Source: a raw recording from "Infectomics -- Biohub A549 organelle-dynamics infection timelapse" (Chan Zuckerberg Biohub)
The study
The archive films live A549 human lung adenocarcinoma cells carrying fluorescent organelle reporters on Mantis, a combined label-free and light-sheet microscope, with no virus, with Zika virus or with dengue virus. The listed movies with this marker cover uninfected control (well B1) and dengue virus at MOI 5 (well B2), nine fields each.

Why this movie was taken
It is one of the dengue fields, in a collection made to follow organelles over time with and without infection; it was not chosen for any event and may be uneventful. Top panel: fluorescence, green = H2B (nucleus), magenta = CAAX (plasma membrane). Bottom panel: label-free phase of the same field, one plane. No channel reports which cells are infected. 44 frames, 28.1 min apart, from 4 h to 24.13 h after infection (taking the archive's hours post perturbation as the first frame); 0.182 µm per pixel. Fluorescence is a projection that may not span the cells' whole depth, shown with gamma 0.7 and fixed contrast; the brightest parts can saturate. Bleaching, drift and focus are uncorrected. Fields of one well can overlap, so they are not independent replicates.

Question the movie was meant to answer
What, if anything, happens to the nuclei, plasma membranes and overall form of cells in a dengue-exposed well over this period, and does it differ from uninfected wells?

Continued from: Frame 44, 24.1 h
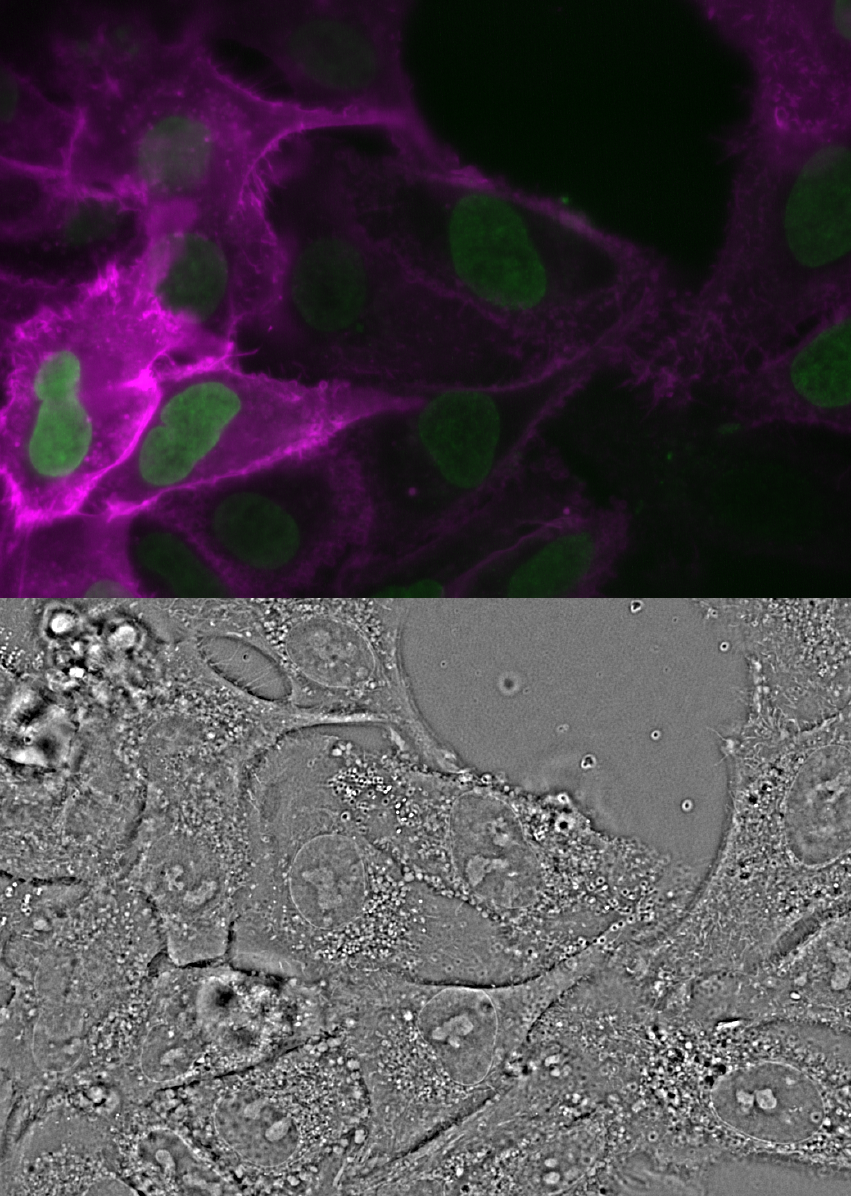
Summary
These A549 cells behave as a migratory, loosely joined epithelium. Actin-driven ruffles, retraction fibres and adhesions make and break contacts, and neighbours fill vacated ground. From 4 to about 8 h, cells cycled between protrusion and withdrawal, and one heavily blebbed cell recovered. By 10.6 h, broader spreading had nearly closed some small holes.

The central cell then collapsed between 12.9 and 13.4 h into blebs with compact H2B, probably by apoptosis. Neighbours covered most of its site by 16.2 h. Two more cells collapsed between 16.6 and 17.1 h and did not recover. Nearby, another cell rounded by 17.6 h, reached telophase at 18.0 h and had two interphase daughter nuclei by 18.5 h. CAAX-bright cells, probably newcomers bleached less than the residents, entered the damaged area, and by about 21–22 h survivors had restored a nearly continuous sheet. A fourth cell probably died by 23.7 h. Most nuclei remained intact at 24.1 h.

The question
Most cells kept intact nuclei, continuous membranes and motility throughout. Four probable deaths appear at 13.4, 17.1 (two) and 23.7 h, with contraction, blebbing and condensed, scattered or faint H2B. One division (17.6–18.5 h) shows that at least one cell could still proliferate. Widespread cytopathic change is absent.

Compared over the same hours, three uninfected B1 fields showed the same ruffling, migration, lobed nuclei and divisions, but only one clear apoptotic collapse (about 12.4 h). Two other dengue-well fields showed at least three and about five, mostly from 17 h. So death looks more frequent in the dengue well, while membrane behaviour and surviving nuclei look alike. This is a count by eye in one well of each kind, so a well effect is not excluded. H2B faded severalfold in both wells, which fits bleaching rather than reporter loss and makes light alone a weaker explanation. Dengue death in A549 cells was reported to become prominent around 48 h (PMC3817122), so these deaths would be early. Without an infection marker, none can be assigned to the virus.

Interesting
1. Deaths were clustered in space and time: the cell that probably died beneath the central remains had moved its nucleus about 23 µm toward that site in the preceding three hours. Collapses also first appeared at 17.1 h in both other dengue-well fields examined. Local infection, death signals from neighbours, a well-wide stress or chance could explain this. The clustering is visible; its cause is very uncertain. Death statistics across all B1 and B2 fields, a caspase reporter and end-point dengue E or NS1 staining would test it.

2. Severe blebbing had two outcomes: one cell recovered by 7.7 h with an intact nucleus, whereas others lost H2B and never respread. In another dengue-well field, one cell stayed blebbed all through with H2B still visible. Cortical damage may be survivable until chromatin collapses. Confidence is moderate for the recovery, low for the rule. Imaging actin, myosin, caspase activity and membrane integrity together would test it.

3. Two CAAX-bright cells entering the damaged area carried notched or pinched nuclei. One was a smooth oval until about 18 h and gained its notch while migrating in, which favours deformation by confinement or tension; the one pinched at 24.1 h could have been lobed already, as some control nuclei are. The shapes are clear; the mechanism is uncertain. Three-dimensional imaging with lamin staining, following nuclei before and after entry and with myosin inhibited, would help distinguish these.

